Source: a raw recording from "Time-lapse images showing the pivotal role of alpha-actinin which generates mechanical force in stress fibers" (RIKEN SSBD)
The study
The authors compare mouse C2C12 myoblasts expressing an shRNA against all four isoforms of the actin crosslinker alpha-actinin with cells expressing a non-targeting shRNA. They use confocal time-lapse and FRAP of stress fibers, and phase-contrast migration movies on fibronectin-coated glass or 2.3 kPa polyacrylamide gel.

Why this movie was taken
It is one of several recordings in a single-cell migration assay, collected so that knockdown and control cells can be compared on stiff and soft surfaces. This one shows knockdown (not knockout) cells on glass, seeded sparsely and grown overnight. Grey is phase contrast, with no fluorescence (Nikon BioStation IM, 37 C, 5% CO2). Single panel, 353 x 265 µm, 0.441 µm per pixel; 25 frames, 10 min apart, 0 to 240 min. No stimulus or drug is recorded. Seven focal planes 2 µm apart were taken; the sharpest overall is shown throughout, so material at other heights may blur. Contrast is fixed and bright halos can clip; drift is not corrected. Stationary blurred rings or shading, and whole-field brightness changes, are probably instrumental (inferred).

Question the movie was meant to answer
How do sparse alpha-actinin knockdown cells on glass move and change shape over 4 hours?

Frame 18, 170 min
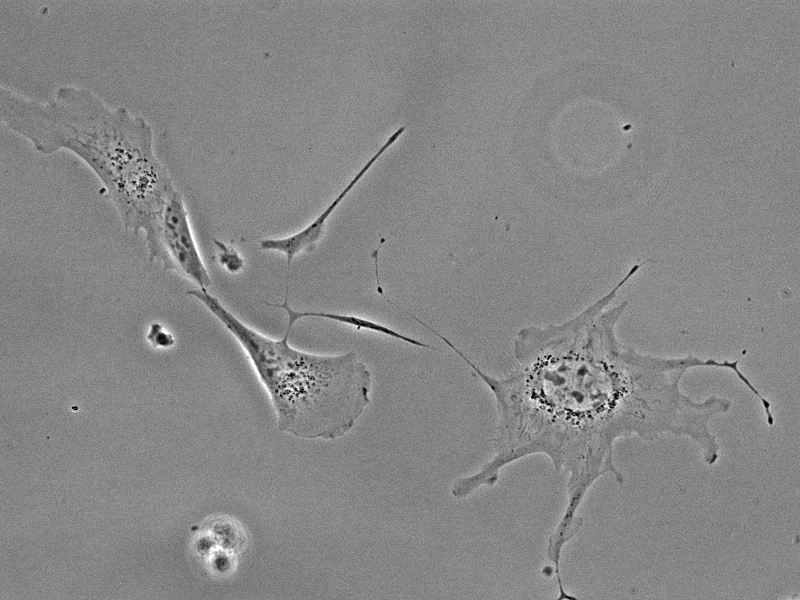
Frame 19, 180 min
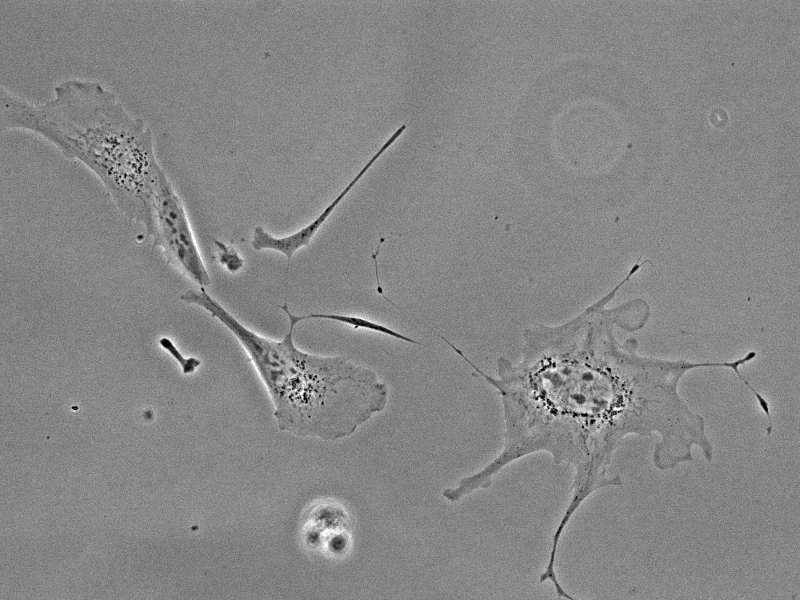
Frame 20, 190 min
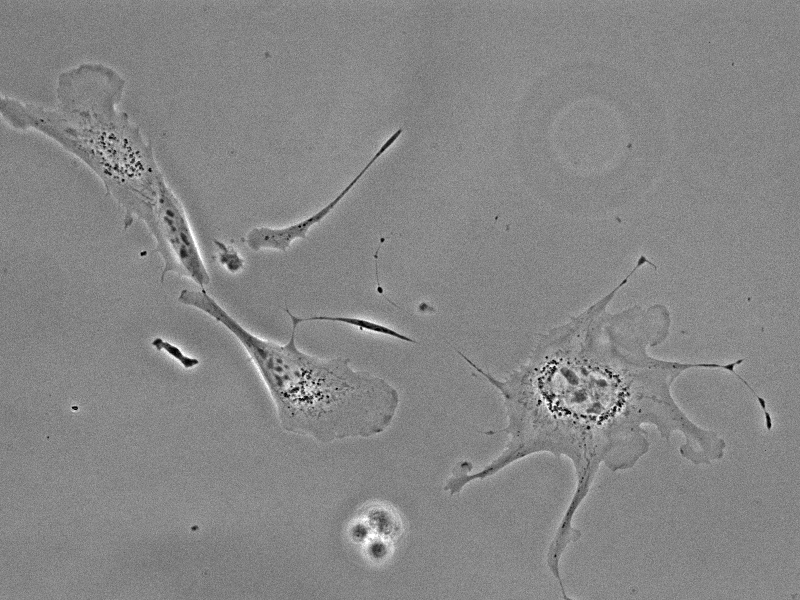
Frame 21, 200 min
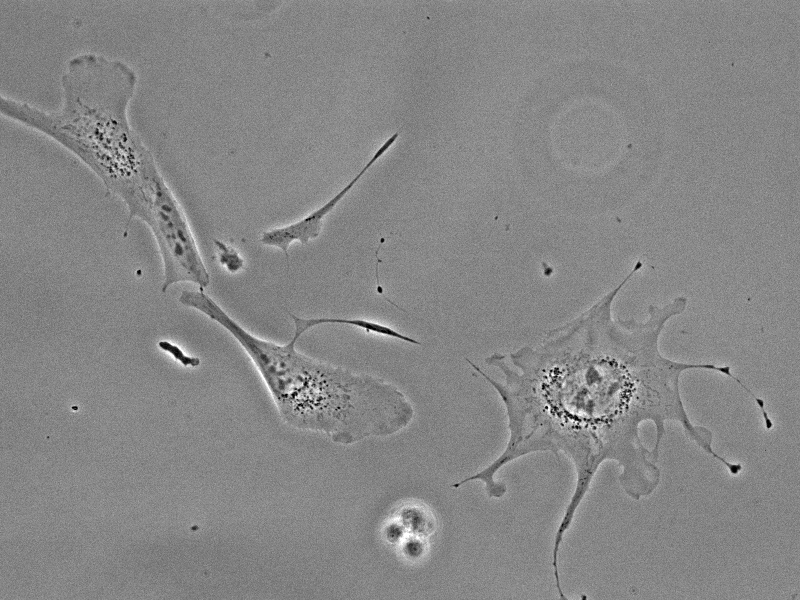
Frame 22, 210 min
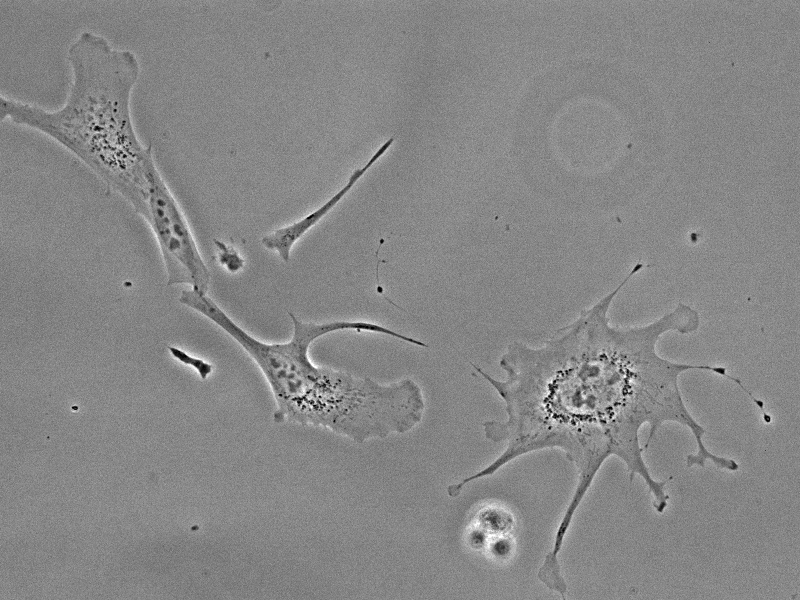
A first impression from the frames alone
A daughter apparently takes back a cytoplasmic fragment its mother lost during division. The fragment was cut off at 100 min and stayed separate for about an hour. At 170 min the right daughter's thin arm meets it. By 210 min the arm is a broad sheet running smoothly into the fragment, and the fragment's thick, phase-dark middle thins. At 220 min granules sit at the base of the arm, and by 230-240 min little but a retracting tip remains. The dark body seems to empty as the daughter's lamella fills, which suggests cytoplasm returning to the daughter (inference). If membranes fused, this would be self-fusion of parts of one former cell in a fusion-competent lineage, without visible differentiation. The daughter spreading over the fragment, or engulfing it, could look the same.

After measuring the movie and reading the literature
A daughter cell takes back a lost fragment
In one dividing muscle precursor cell, a strip of cytoplasm was left behind; about an hour later one daughter touched it, and over the next 70 minutes the strip appeared to drain into that daughter, though whether their membranes truly fused was not tested.

Complete severing and membrane fusion, the two things the boldest claim needs, cannot be tested in this unlabelled movie, and it rests on one event in one division.

The left cell rounds up between long processes. One, running to the neighbouring cell, is joined to the mother by a thin thread at 90 min and lies about 13 um from the daughters at 100 min. For the next hour it behaves as an anucleate fragment over 50 um long, extending small sheets at its free tip. Its other end touches the second cell until 150 min and then lets go without draining.

At 160 min the right daughter sends a spike towards it, and at 170 min one strand joins them. The strand changes little for 30 min, is a sheet at 210 min, and the dark body then fades: 28,233 units at 200 min, 13,848 at 220, 2,640 at 230, none at 240. Dark spots first seen in the fragment are next seen at its base and in the daughter's sheet, although none was tracked singly. No boundary, outline or vacuole is visible. The two other fragments of this division, not joined by a daughter, persisted, one by a noisy measurement and one by eye.

So the observation stands, 1 of 1. That the contents became continuous with the daughter is likely; fusion is not proved. Against it: the smooth join with the second cell came apart, so smoothness is no test, and fading could partly be flattening. The main rival is an uncut, invisible thread. The ridge search was within background in 5 of 7 gap frames and would have seen a thread ten grey levels deep, but at six levels it would have missed it in 3 of those 5 frames, and two frames scored above background. The left daughter reoccupies processes still connected to it, so that route exists here.

No projection or averaging was used. Showing one plane of seven hides overlap in depth, and the 10 min interval could hide a brief thread or tear; neither would make a strip disappear while neighbours stay sharp (inference).

None of five other movies shows this geometry, so no role for alpha-actinin can be judged. The probable source paper was identified but not read. The nearest paper opened has daughters respreading along retraction fibres that can be severed. What is left as new is one daughter draining a stranded fragment, not found in a title-and-abstract search. A photoactivated marker in the fragment, a membrane dye and intervals under one minute would decide it.

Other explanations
1. An unseen membrane thread was never cut, so the fragment was drawn back as a process without fusion (about 35%). For: joined by a thread at 90 min; the left daughter reoccupies processes still connected to it; implanted threads 6 grey levels deep scored only 1.16-1.66, so 3 of the 5 frames below would have missed one (background 95th percentile 1.28); the faintest real remnants score 1.3-1.4; 100 and 130 min scored above background (1.51, 2.56; edge or halo suspected, not shown); only the nearest gap was searched. Against: 5 of 7 gap frames (110, 120, 140, 150, 160 min) scored 0.95-1.15, within background, where threads 10 levels deep score 1.7-2.3 and visible threads 3.5-5.4 (all).
2. The daughter spread over or under the fragment, which flattened (about 10%). For: no depth information; deficit cannot tell flattening from emptying. Against: it shortens from its far tip and leaves no outline at 240 min.
3. Engulfment or nibbling (about 7%). Against: no cup, inner body or vacuole seen; the speck seems to stay outside.
4. Contact only, with independent retraction or death (about 3%). Against: 2 of 2 unjoined fragments persist (a check and overview); spots appear in the daughter's sheet.
5. Display or focus artefact (<1%): other objects stay stable and sharp.

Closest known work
Nearest opened: PMC7614879 (passages). Mitotic cells stay tethered by retraction fibres, daughters respread along them into the mother's footprint, and Ras-V12 severs fibres. Same: division, severed links, respreading. Left as new: a thick, motile, anucleate strip, apparently severed, met again and drained by a daughter; the passages read report no such event.
PMC11347286 (opened in passages): same group and knockdown; no fragments.
Abstract only, not opened: PMC10167995, severed C. elegans axon pieces re-fuse; same idea of self-fusion, but neurons, injury and a known fusogen. PMC13047055, daughters re-coalesce when segregation fails; nucleated sisters, not a fragment. PMC12341899, enucleated cells migrate; no fusion. PMC11473597 and PMC7617726, migrasomes on retraction fibres, released or taken up; micron-scale vesicles, not a strip over 50 um long. PMC10177410, C2C12 fusion between differentiating nucleated cells.
Searches for fragments re-fusing with their cell gave no matching report; titles and abstracts of open papers only.

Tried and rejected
Daughter spread area: segmentation clipped at the box edge and included halos. Axis profiles across the join at 190-200 min left the fragment body; profiles are not used as boundary evidence, which is by eye. First minimum-cost path test could not separate a faint positive control from halo shading; replaced by a ridge test with implanted threads, which still misses the faintest. Spot identity tracking: interval too coarse. One of two drift markers failed to lock. Repeats: no suitable geometry. Wrong id guessed for the source paper.

